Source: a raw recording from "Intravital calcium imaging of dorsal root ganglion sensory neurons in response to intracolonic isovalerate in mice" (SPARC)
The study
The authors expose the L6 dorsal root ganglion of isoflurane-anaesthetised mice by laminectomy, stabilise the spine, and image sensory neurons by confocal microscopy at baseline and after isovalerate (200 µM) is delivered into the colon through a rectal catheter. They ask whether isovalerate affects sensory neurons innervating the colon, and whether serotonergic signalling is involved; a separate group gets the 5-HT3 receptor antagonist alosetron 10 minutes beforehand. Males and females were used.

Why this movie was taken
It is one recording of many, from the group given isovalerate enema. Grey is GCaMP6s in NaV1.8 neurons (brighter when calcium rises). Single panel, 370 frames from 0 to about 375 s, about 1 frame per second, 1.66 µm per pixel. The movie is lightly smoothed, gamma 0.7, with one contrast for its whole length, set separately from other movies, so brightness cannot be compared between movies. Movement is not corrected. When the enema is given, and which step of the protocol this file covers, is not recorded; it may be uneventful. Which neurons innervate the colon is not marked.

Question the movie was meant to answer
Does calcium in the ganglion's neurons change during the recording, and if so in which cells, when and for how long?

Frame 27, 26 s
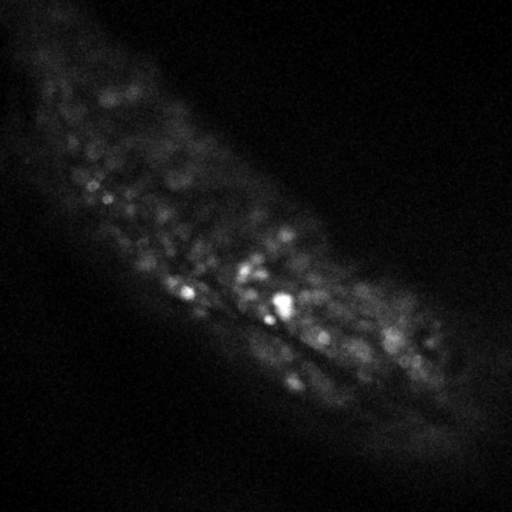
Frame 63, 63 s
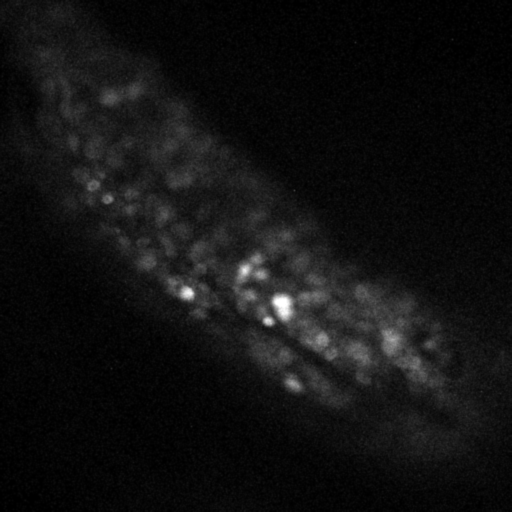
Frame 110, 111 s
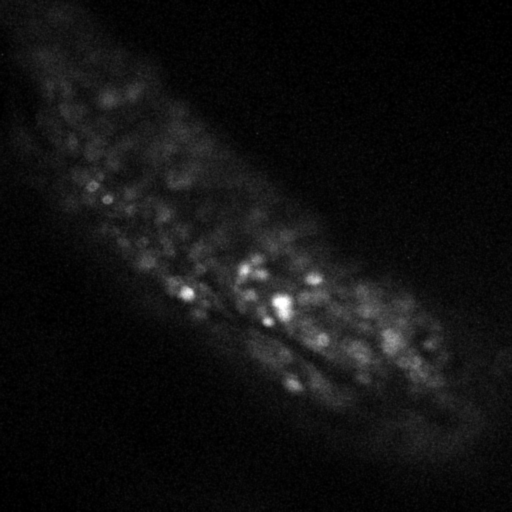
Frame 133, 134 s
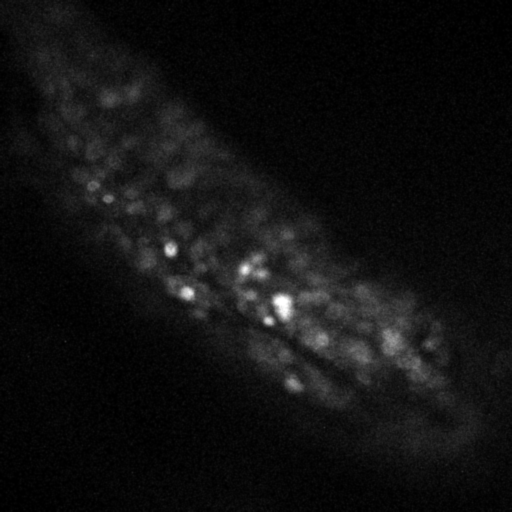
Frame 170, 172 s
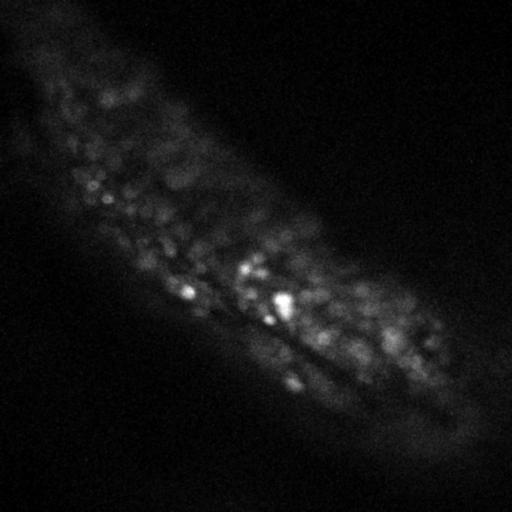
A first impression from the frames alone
One neuron rises about every 31 s for nine beats, then slips by about 10 s. Noted rises are at about 24, 54, 88, 116, 149, 180, 211, 244, 275 and 317 s. The intervals are about 30, 34, 28, 33, 31, 31, 33, 31 and then 42 s. The sheets show the same spot raised at 117, 149 and 317 s. Other bursters are far less regular. The slip is new in this reading: the beat expected near 307 s arrives at about 317 s, just after the small group rise at 311-313 s, and no later beat is noted. Inference: an afferent of a rhythmically contracting organ would show both regularity and a disturbed beat if the organ's rhythm was disturbed; an intrinsic oscillator reset by input is the alternative.

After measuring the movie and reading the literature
A sensory neuron that fires every half minute
In one live anaesthetised male mouse, a single sensory neuron flashed with calcium about every 31 to 32 seconds in two separate recordings (24 flashes), with one pause of 42 seconds that came after its largest flash in the main recording, and then resumed its usual interval.

What makes it beat is untested: there is no nerve block, organ pressure, target label or enema time. What is seen is one neuron in one of four mice.

A dim neuron at the far end of the L6 ganglion, across the dark band, fires short calcium bursts with nearly nothing in between. In the main movie there are eleven. The first nine come every 31.3 s with a CV of 0.073; the tenth comes 42.5 s after the ninth; the eleventh 31.2 s later. The reader was right on rhythm and slip and missed the last beat. The old schedule was not regained, but that is a single event.

The movie is one confocal plane, lightly smoothed, at about one frame per second. None of this makes an isolated soma flash: the annulus is flat, local motion and the dark band do not follow the beat. Spikes within a burst and events below noise would be lost, and short bursts are sampled by a few frames.

The best support is the sister recording, Image1, of the same field: the same soma beats 13 times at 32.1 s, CV 0.096. Ranking by CV depends on thresholds. Some sites near noise score as low or lower, but among sites with clear signal this cell is first in both recordings. Two other sites are semi-regular for part of a movie, so it may be the extreme of a few slow bursters. In three other mice too few sites qualify for absence to mean much.

The group rise at 311-314 s did not cause the missed beat: that beat was overdue already, and larger rises elsewhere did not delay the cell. Over 22 intervals, a larger burst tends to precede a longer wait (detrended r=0.62, p 0.0023; 0.54 without the slip), and simulated sampling error does not produce this. The slip follows the largest main-movie burst. Against it: found after looking, Image1 alone is not significant after detrending (r=0.41, p 0.19), and area predicts only 33.7 s. Ordinary jitter does not tell a restarting timer from a clock.

I favour a burst generator with size-dependent recovery, at about 0.5. It could lie in the neuron or in a contracting organ that it senses; known afferents do burst with bladder pressure events and respond to rectal contraction. Nearest opened work is in vivo spontaneous DRG activity in PMC11017743, without such a rhythm in the passages read. The decisive test is nerve lidocaine with simultaneous pressure.

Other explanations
1) Slip caused by the group rise at 311-314 s. The late beat (316.5 s) comes just after it. Against: that rise begins about 311-313 s, after the beat was already overdue at about 305 s; the rise peaking at 249 s left the interval at 31.7 s; a beat near the 351.6 s rise was at its normal interval; in Image1 the big rise near 209 s was followed by the shortest interval, 27.1 s. Cause of the slip by this rise: about 0.1. Marginal for some shared drive: population rise at the beat in main, shift p 0.055. 2) The slip was a disturbance of an organ's rhythm: untestable here, about 0.25. 3) Rhythm generated by organ contraction and sensed by an afferent: fits afferent bursts at bladder pressure events and contraction-sensitive rectal afferents; against, no second location shares the beat, though one dim focal plane samples few pelvic afferents. About 0.45. 4) Vascular motion in the ganglion (PMC12140901): band and local motion not beat-locked, and that paper saw no clustered firing in uninjured ganglia. About 0.05; the band is only presumed a vessel. 5) Focus, motion or scan artefact: below 0.02. 6) Chance pick of the most regular of many sites: unlikely, since the same soma is first in two recordings under the signal filter. 7) Surgical irritation causing ectopic discharge: not excluded, part of the intrinsic share.

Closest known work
NEAREST: PMC11017743 (opened by keyword): spontaneous GCaMP6s transients in L4 DRG in vivo, from the periphery or possibly the soma. Same: method and spontaneous transients. Left as new: a regular beat of about 31-32 s in one neuron, held across two recordings, with the slip. PMC12140901 (opened): clustered DRG firing set off by vascular motion after nerve injury; here one cell, no local motion. PMC9602904 (opened): bladder afferent bursts with transient pressure events ex vivo; resembles the organ reading, but multifibre. PMC3791392 (opened): rectal endings fire under stretch at about 2.8 s intervals. PMC6288476 (opened): muscular afferents respond to contraction. PMC6513768 (opened): colorectal afferents mostly in L6, under 10% of its neurons; evoked, ex vivo. PMC9522796 (opened): neonatal trigeminal spontaneous transients; no regular clock in the passages read. Not opened: PMC13134435, PMC10844222, PMC7316801.

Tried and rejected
Alternating long and short intervals (lag-1 r=-0.79, p 0.014 in the first eight main intervals): -0.01 in Image1 raw, -0.42 after detrending, so not established. Timer restart from growing k-beat spread in Image1: weakened by the period trend. A fixed external clock from the flat spread in main: not kept, as the slip was not recovered. My earlier statement that no site in three other mice came near this cell: narrowed, since threshold-dependent low CVs appear there (0.14-0.15) and few sites pass the signal filter. Transient width does not predict the wait (r=0.10) and area does so less well than peak. Template fits gave no usable onset error for 5 of 11 beats, so half-rise times are used.

